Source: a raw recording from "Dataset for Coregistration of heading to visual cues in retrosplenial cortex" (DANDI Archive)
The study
The authors image calcium activity in mouse retrosplenial cortex, in local neurons or in axons arriving from other areas, while a motor turns a chamber with visual cues around the head-fixed, walking mouse. They ask how this region relates the sense of heading to visual landmarks.

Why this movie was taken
It is one of many recordings made to compare activity with heading under different cue conditions; nobody chose it for what it shows. Awake female mouse SKKS093, chamber with identical cues on opposite walls; whether the lights were on is not recorded. One panel: two-photon fluorescence of axons and boutons from the anterodorsal thalamic nucleus, virally labelled with GCaMP (6s in the file, 7b in the paper), brighter when an axon is active. The chamber is still from 0 to 3.8 s, then turns at about 20 degrees/s to the end; full turns are completed at 22.6 and 40.8 s. Heading starts at about -2 degrees. 180 frames cover 0 to 53.7 s, about 0.3 s apart, each averaging 3 raw frames; pixels are 1.09 µm after 2x2 binning, with light smoothing and fixed contrast. It is an excerpt of a longer recording, with no motion or bleaching correction. The view may be rotated or mirrored.

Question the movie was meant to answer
Does the fluorescence of these axons and boutons change with chamber rotation or heading, and if so, where and when?

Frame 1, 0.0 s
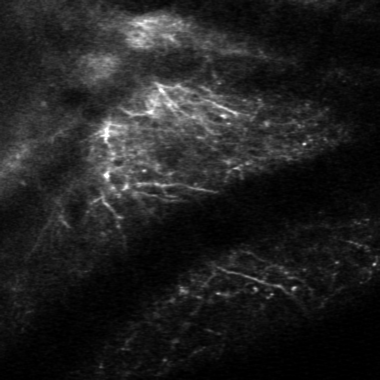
These are axons of anterodorsal thalamic neurons, which carry head-direction signals into retrosplenial cortex. In other work, each such neuron fires mainly around one preferred heading, and the population acts like a compass, updated by vestibular and self-motion signals and anchored by visual landmarks. Spikes let calcium into axons and boutons, where GCaMP brightens within a fraction of a second and fades more slowly.

Because the head is fixed, turning the chamber moves the landmarks without the vestibular input of a real head turn. If the axons follow the cues, a tuned bouton should brighten at a particular chamber angle, about every 18 s; the identical opposite cues could make that every 9 s. Whether the cues are lit is unknown.

Now the chamber is still, near -2 degrees. The labelled axons form a dense mesh of branching fibres and point-like boutons, with a sparser arbor across a broad dark band that is probably the shadow of a surface vessel. Small round gaps in the mesh are probably unlabelled cell bodies or capillaries. Some branches and boutons are bright, but one frame cannot separate active axons from thick or strongly expressing ones, so this is only the baseline for comparison.

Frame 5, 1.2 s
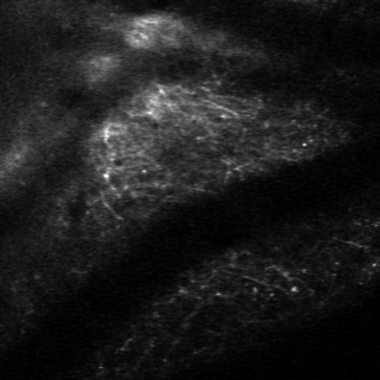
A subset of thalamic axon branches loses most of its GCaMP signal over this second, although the chamber has not yet moved, so rotation cannot be the cause. The long fibres beside the vessel shadow fade steadily until they nearly merge with the mesh, as do branches at the mesh's upper edge and the main fibre of the sparser arbor. Several compact boutons and the mesh itself change much less.

A gradual loss over about a second fits calcium clearing after firing that ended before or near the start of the excerpt, perhaps in head-direction neurons whose activity was dropping. A shift in focal depth is less likely: the mesh's small dark gaps stay as distinct as before and its boutons hold their places while the fibres fade along their whole visible length. A small tilt could still contribute, since a few fine segments in the sparser arbor become clearer. The starting frame is therefore not a settled baseline, and brightness changes after rotation begins must be judged against this.

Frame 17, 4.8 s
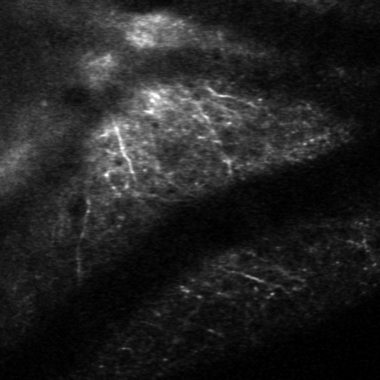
Several thalamic axons switch on together about a second after the chamber starts turning, when it has moved only some 10-20 degrees. Until 4.2 s the population stays quiet and keeps dimming, apart from a small branch at the far edge of the sparser arbor that brightens by 3.0 s, before any rotation. Then, within 0.6 s, GCaMP rises along long stretches of fibre in the dense mesh, beside the vessel shadow and in the sparser arbor, as expected when spikes admit calcium all along an axon.

Most of these are not the fibres that faded earlier, though the sparser arbor's main fibre does return. Different axons taking over would fit head-direction cells with different preferred headings. A startle, walking or arousal change at motor onset could also recruit them. The gaps in the mesh hold their places, making sideways movement unlikely, but a focal shift as the animal moves remains possible. Recurrence at this chamber angle is the test.

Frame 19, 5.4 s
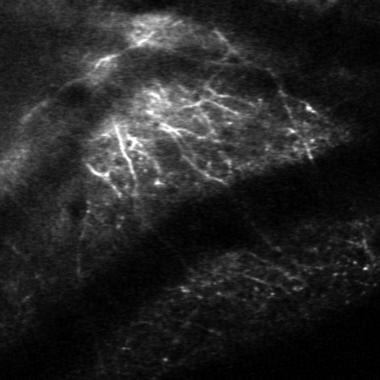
Many branches of thalamic axons are now active together, most likely through a burst of spiking that follows the start of rotation. Within 0.6 s, as the chamber passes about 27 degrees, long smooth fibres emerge almost everywhere: through the dense mesh, arching along and across the dark band above it, and faintly into the vessel shadow. Fluorescence over the whole field rises by roughly a third above its level before rotation. The sparser arbor's main fibre, however, dims beside newly visible branches.

A shift in focal depth explains this poorly. The small dark gaps in the mesh stay where they were and equally distinct, and most boutons remain, so bright axons are being added to a largely unchanged background. The steep axon in the outer mesh reached half its rise along its whole visible length at about 4.7 s, as spikes invading one axon would produce.

Head-direction cells with different preferred headings should not all light up at once. One widely branching axon could supply several of these fibres, but arousal, walking or the onset of visual motion probably recruits the rest. Nothing recorded here separates those causes.

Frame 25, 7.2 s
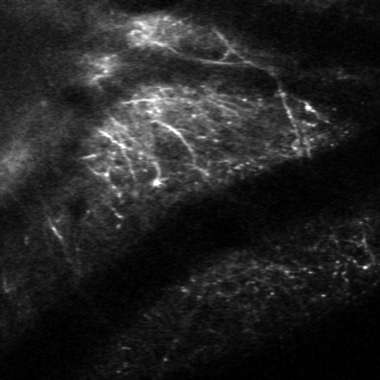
Activity passes from one group of thalamic axons to another as the chamber turns from about 27 to 62 degrees. The straight fibre and the branched tree prominent in the mesh at 5.4 s fade over about a second and a half, while an oblique fibre near the first and an arching one along the mesh's upper edge emerge from about 6.6 s. Calcium clearance after spiking would give such a fade, and head-direction cells handing over activity would exchange axons in this way.

The small gaps in the mesh and most of its boutons keep their places and contrast, so the imaged plane has not moved far. A slight shift may add to the turnover: a pair of strands gives way to one curved axon whose visible far end shortens, which calcium loss alone does not readily explain. The sparser arbor's long smooth fibres also vanish, leaving mostly boutons.

The axon beyond the dark band and the axons near the mesh's tip strengthen until about 6.6-6.9 s, and a bouton cluster low in the mesh brightens, probably through firing. One pass through these angles cannot show whether any of them prefers a heading.

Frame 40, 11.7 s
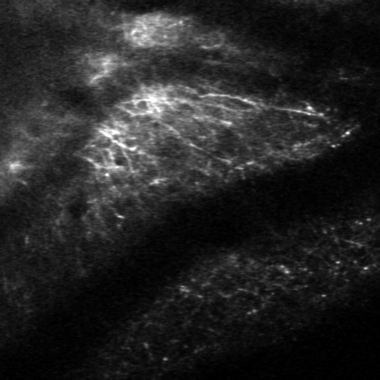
Different thalamic axons take over from one another as the chamber turns from about 65 to 150 degrees, most likely through changing activity. The curved axon's far end fades by 8.7 s while a straighter continuation strengthens, then also dims. The axon beyond the dark band falls to half its peak over about three seconds, slow enough for calcium clearance after prolonged spiking. By 10.8 s an oblique fibre at the mesh's outer side brightens, and by 11.7 s a long axon stands out along its upper margin, toward the tip.

Many boutons in the sparser arbor, the mesh's gaps and the hazy patches beyond the dark band persist throughout, which argues against a large depth change. Head-direction neurons with different preferred headings could produce this turnover. But the oblique fibre occupies nearly the course of one visible at 7.2 s, so a single heading preference does not explain it simply, unless closely parallel axons are involved. Recurrence on the next turn remains the test.

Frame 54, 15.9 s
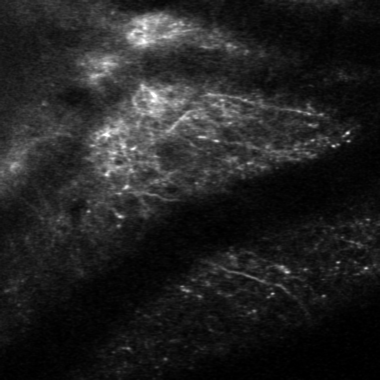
Separate thalamic axons light up one after another as the chamber turns from about 150 to 230 degrees, with time courses that look like spiking. A steep axon in the outer mesh brightens along its length by 12.3 s, peaks near 12.9 s and falls to half in about two seconds. A bent axon in the mid-mesh follows, all its parts reaching half-rise near 13.0 s, and is fading by 15.3 s. By 15.9 s a long axon appears in the sparser arbor. Fast onset with slower decline is what calcium entry and clearance should produce in GCaMP, and staggered onsets fit neurons with different preferred headings.

The steep axon follows the same course as the one that lit just after rotation began, about 150 degrees earlier. Spiking at two such different angles does not fit one stable heading preference, unless two axons run together or the compass had not yet locked to the cues.

Persistent boutons and gaps argue against a large depth change. The bent axon's far half vanishes before its near half, so thinner parts sinking into the background or a small tilt may contribute. The upper-margin axon dims by 13.2 s and returns by 14.4 s, which a single smooth heading peak would not predict.

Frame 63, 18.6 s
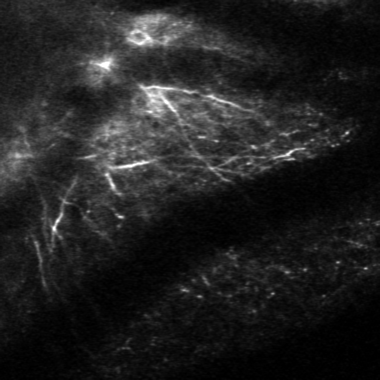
A new group of thalamic axons becomes active, probably in two or three staggered bursts, as the chamber turns from about 230 to 280 degrees. By 16.8 s thick straight segments appear in the mesh, along its vessel-side edge and at its outer margin; the thick mid-mesh segment reaches half its rise along its whole length at about 16.7 s. An oblique axon then crosses the mesh. Its end nearest the upper margin is bright by 17.4 s, and the rest rises nearly together by 18.0 s. A long branch along the upper margin joins at about 18.1 s and peaks at 18.6 s, near 280 degrees. Spikes cross an axon this long within milliseconds, so the half-second lead at one end more likely means a second fibre lies there than that a signal is travelling.

The mesh's small gaps remain distinct, and a mid-mesh bouton pair stays bright, so a shift in depth need not explain the change. A small ring beyond the dark band also brightens. It could be active axon looping around an unlabelled cell, but slight focusing there is possible. The sparser arbor's long axon is nearly gone by 17.4 s, as calcium clearance would allow.

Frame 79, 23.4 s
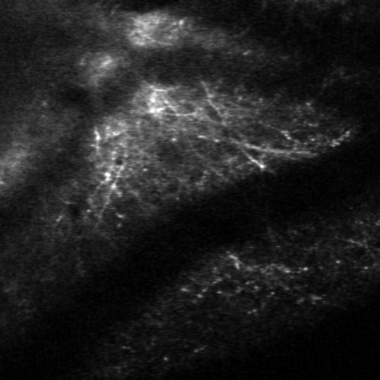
The thalamic axons active at 18.6 s fall silent, and a different set switches on as the chamber completes its first turn. The straight segments, the upper-margin branch and the oblique axon lose half their signal in about 1.5-2 s along unchanged courses, as calcium clears. The mesh's small gaps keep their contrast and places, so no return of the focal plane is needed to explain this. The ring beyond the dark band weakens too, in step with the axons.

By 21.9 s an axon along the oblique axon's course brightens again, without the ring or thick segments. A second burst of spikes in that axon or a close neighbour fits this, though it dims quickly.

By 23.4 s new axons appear in the outer mesh and along the vessel side, about 17 degrees into the second turn, close to the angle of the 4.8 s switch-on. No motor start can explain these. But they are not the fibres that lit then: the two patterns do not resemble each other. The same chamber angle has therefore drawn different axons on successive turns, which does not support heading tuning that was already stable at the start.

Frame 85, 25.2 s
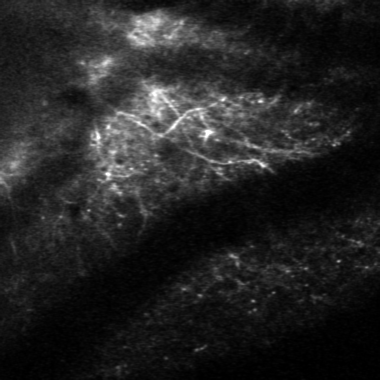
Another group of thalamic axons fires as the chamber moves from about 17 to 51 degrees into its second turn. The steep axon in the upper mesh is lost by 24.3 s, as a thin oblique fibre appears beside its course. A bent axon then brightens, its near, middle and far stretches reaching half-rise within about 0.2 s of each other near 24.4 s, as expected when spikes admit calcium throughout one axon. A curved axon fills in along the vessel side and a compact bright varicosity appears in mid-mesh. The long vessel-side fibres, the mesh's small gaps and many boutons persist, so a change of focus is unlikely to be the main cause.

The central bend follows the course of the axon that peaked near 14 s, when the chamber stood at about 195 degrees, so this stretch has now brightened at two very different angles. One stable heading preference would not do that, though two axons may share the course, since their outer parts differ.

Many fibres also emerged near 30 degrees on the first turn, but they are different fibres. The coincidence of angle is therefore not a repeat of the same activity.

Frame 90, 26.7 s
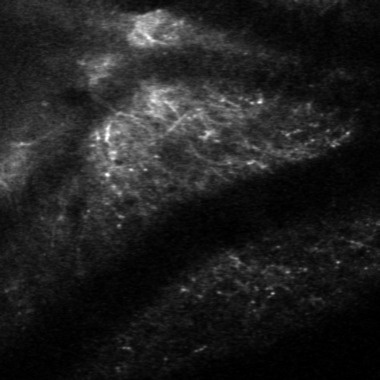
The thalamic axons prominent at 25.2 s fade over about 1.5 s as the chamber turns from about 51 to 80 degrees, most likely because firing has stopped and calcium is being cleared. The bent axon and the curved vessel-side axon dim progressively but remain faintly visible along their old courses, and the boutons and gaps of the mesh hold their places. The bent axon's inner end drops out by 25.5 s and its elbow weakens before the limbs on either side. Thinner stretches would sink into the background first, though sloping parts leaving focus could do the same.

Meanwhile a short, steep segment at the mesh's outer edge appears by 26.1 s and strengthens to 26.7 s, and a thin fibre sharpens within the hazy patch beyond the dark band. These are probably newly active axons.

Fibres also faded between about 30 and 65 degrees on the first turn, but different ones, so this is no evidence of heading tuning.

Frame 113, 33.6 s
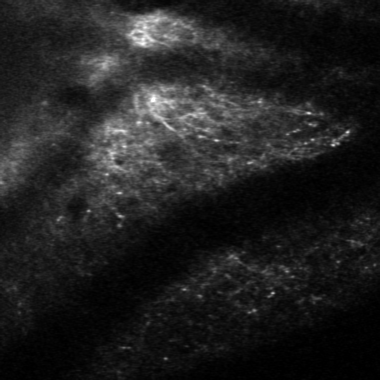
Several thalamic axons fire together between 27.9 and 29.1 s, as the chamber turns from about 105 to 130 degrees, after a lull in which most fibres had faded. Three roughly parallel axons stand out in the upper mesh, along with a long one beyond the dark band. All reach half-rise at about 28.7 s along their whole visible length, peak near 29.5 s at about 135 degrees, and fade to half in roughly two seconds along stable courses. This is what a burst of spikes followed by calcium clearance should produce. The mid-mesh bouton pair, the gaps and many sparse-arbor boutons persist.

By 32.1 s an oblique axon replaces them, fading by 33.6 s as a beaded strand strengthens near the mesh's tip. A ring like that of 18.6 s is again visible beyond the dark band.

None of the parallel axons, nor the one beyond the dark band, was lit near this angle on the first turn, so they have no heading preference that held across both turns. Near 210 degrees, however, the overall pattern of fibres and boutons does partly resemble that seen at 15.3 s, at nearly the same angle one turn earlier.

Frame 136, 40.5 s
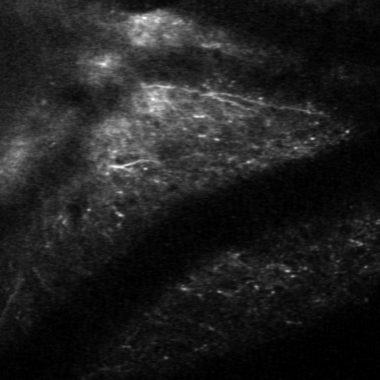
The upper-margin thalamic axon fires again at the chamber angle where it fired one turn earlier, the first convincing repeat of a single axon. It reaches half its rise along its whole length at about 36.2 s, peaks near 36.9 s at about 282 degrees, dims to half by about 38.4 s and nearly vanishes by 39.3 s. On the first turn the same course, including its short side branch, peaked at 18.6 s, also near 282 degrees. This is what an axon tuned to a heading, or to a visual cue seen from it, should do. The small boutons beside it, the mid-mesh pair and the mesh's gaps persist, so it stays near focus.

Two appearances of one axon cannot prove tuning, and posture locked to the chamber could do the same. It also partly reappears by 40.5 s, near 354 degrees, joined by a diverging strand. The margin axon lit near 145 and 195 degrees on the first turn lies farther toward the mesh's tip and is a different one.

Elsewhere, a long fibre in the outer tissue brightens at 34.8 s, weakens, then strengthens at 37.2 s before fading, and the steep outer-mesh axon returns weakly near 250 degrees. A forked axon appears in the outer mesh by 40.5 s.

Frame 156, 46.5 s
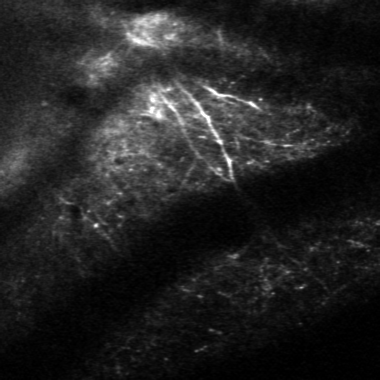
Thalamic axons repeat two earlier patterns as the chamber turns from about 354 to 112 degrees, with a lull between them. At 41.4 s, about 12 degrees into this third turn, an oblique axon toward the vessel side and a fibre in the outer mesh light up along the courses seen at the same angle one turn earlier. Neither was part of the 4.8 s switch-on. By 43.5 s they are nearly gone and the mesh looks slightly hazier. Boutons lose little contrast, so this is mainly low activity.

From 44.4 s a horizontal, branched axon brightens toward the mesh's tip, then dims, probably through its own rise and fall in firing. As it dims, two steep, roughly parallel axons and an upper-margin segment strengthen through 46.5 s. They follow the courses of the parallel group of 29.1 s, and the angle is again near 110-130 degrees. The thinner one shows first as faint fragments; it is dim, and a brief sideways jolt of about a micrometre near 45.3 s blurs it.

Two groups have therefore returned at their angle on consecutive turns, as tuned axons would, but neither appeared there on the first. The lull near 50 degrees also contradicts the second turn.

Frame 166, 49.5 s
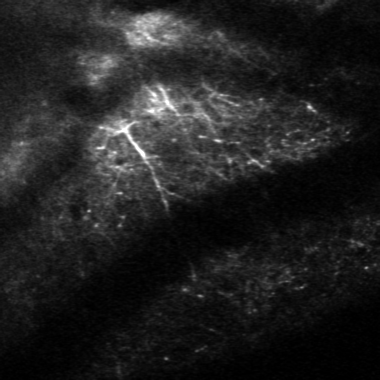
Thalamic axons hand over again as the chamber turns from about 112 to 170 degrees, mainly through changing activity. The thick parallel axon and the upper-margin axon stay bright until 47.4 s, then dim over about two seconds along stable courses, as after a burst of spikes. The thinner parallel axon fades less evenly: its lower half is faint at 48.0 s, clearer at 48.6 s, then fades while its upper end stays bright.

A branched axon switches on in the inner mesh from 48.9 s and is bright by 49.5 s. It looks fragmentary at first, but its five measured stretches rise together within about half a second, so its dimmer parts simply became visible later. It had not lit at any time before this.

Near 125 degrees a long axon also shows beyond the dark band with the parallel ones, following the same course as on the second turn. The whole group has thus repeated at one angle on consecutive turns, though not on the first. Against simple tuning, the oblique vessel-side axon of 41.4 s brightens again by 48.9 s, some 140 degrees later.

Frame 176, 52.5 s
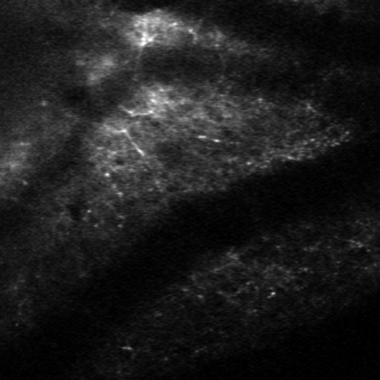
The branched inner-mesh thalamic axon loses signal over about two seconds as the chamber turns from about 170 to 230 degrees, most likely because its firing has stopped and calcium is being cleared. It stays bright to 50.4 s and keeps its course as it fades. Its vessel-side half is nearly lost by 51.9 s, while the half nearer the branch point still holds about half its peak at 52.5 s. Thinner branches clear calcium faster and sink into the background sooner, though a slight tilt of the plane could add to the difference. The mesh's small gaps keep their contrast, so a large depth change is unlikely.

The mid-mesh bouton pair persists throughout. By 52.5 s a short curved axon stands out near the upper margin, and a branch brightens in the hazy patch beyond the dark band, sending a faint fibre into it; both are probably firing.

The branched axon was not lit near this angle on either earlier turn, so it gives no support to a fixed heading preference.

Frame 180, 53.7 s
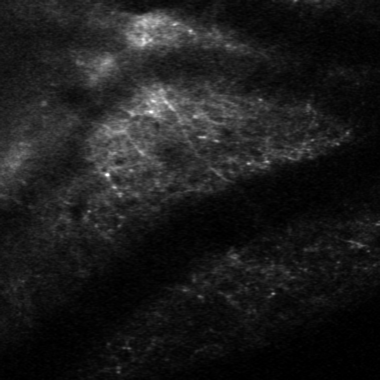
One long thalamic axon switches on almost at once as the chamber turns from about 230 to 255 degrees, probably through a burst of spikes. Only its upper end is faintly visible at 53.4 s; by 53.7 s its parts have risen together and it runs obliquely across the mesh to the vessel side. Such near-simultaneous filling fits calcium entry along a whole axon. A strand along the vessel edge sharpens with it, so a slight focal shift may add to the effect, and one frame cannot show how the signal would have decayed.

Meanwhile, the branched axon and short curved axon fade along stable courses, consistent with calcium clearance. The branch beyond the dark band also fades and its faint fibre disappears.

An oblique axon crossed the mesh at 255-280 degrees on the first turn, but none was noted there on the second, and the overall patterns do not match. Across nearly three turns, several axons return at the same chamber angle on consecutive turns once the first half-turn is over. That favours heading- or cue-related activity, but no axon is shown to repeat on all three turns.

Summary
Anterodorsal thalamic axons carry head-direction signals into retrosplenial cortex. In other work, each neuron fires around a preferred heading, and landmarks help anchor that preference (PMC10932540). Spikes admit calcium, which brightens GCaMP quickly and fades more slowly.

Here, different axons were active in turn throughout. Vessel-side axons faded by 1.2 s, before rotation. Many fibres lit together at 4.5-5.4 s, just after rotation began. Later groups followed, among them a bent axon (14 s), an upper-margin axon (18.6 and 36.9 s), parallel axons with one beyond the dark band (29.4 and 47 s) and a branched axon (49.5 s). Most measured axons rose nearly together along their length and lost half their signal in 1.2-3 s, as spiking and calcium clearance predict. The mesh's small gaps kept their places and contrast, and sideways drift stayed near 2 µm or less, so activity explains most of the turnover. Small focal shifts could still affect thin or sloping fibres.

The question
Yes, in part. Total fluorescence rose by about a third within 1.6 s of rotation onset and stayed high until about 15 s. Three other recordings of these axons, in this and two other mice, also rose by about 10-20% after onset, so a response to the start of rotation is likely. Visual motion, walking and arousal cannot be separated. Activity also changed before rotation.

Heading dependence is supported but not proven. From the second half of turn one onward, the pattern of bright axons was most alike one full turn apart. Repeats include the upper-margin axon near 282 degrees (turns one and two), oblique and outer-mesh axons near 11-18 degrees, and the parallel group near 120-135 degrees (both turns two and three). The last two groups were not lit at those angles on turn one, and the first half-turn did not repeat. No similar peak at one full turn appeared in the three other recordings. There was no peak at half a turn, which the identical opposite cues might have produced.

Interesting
1. The pattern began to repeat only after the first half-turn. The thalamic compass could have settled onto the cues after rotation began. Head-fixed rats' head-direction cells underestimate the start of rotation (PMC9770022). Confidence is moderate for the repeat, low for the cause, since posture locked to chamber angle could act similarly. More turns, with cues shifted or lights off and running and pupil recorded, would decide.

2. Some courses lit at unrelated angles: the steep outer-mesh axon near 20 and 170 degrees and weakly near 250, and the central bend near 195 and 45. The compass may have drifted, or two axons may share a course. Confidence is fairly high in the matched courses, low in the cause. Sparse labelling with volumetric imaging would separate these.

3. A mid-mesh bouton pair stays visible for most of the movie while long axons come and go, but it is weak at 0-1 s and near 10-13 s. It could have strong expression or frequent input. A structural red marker and spike blockade would separate these.

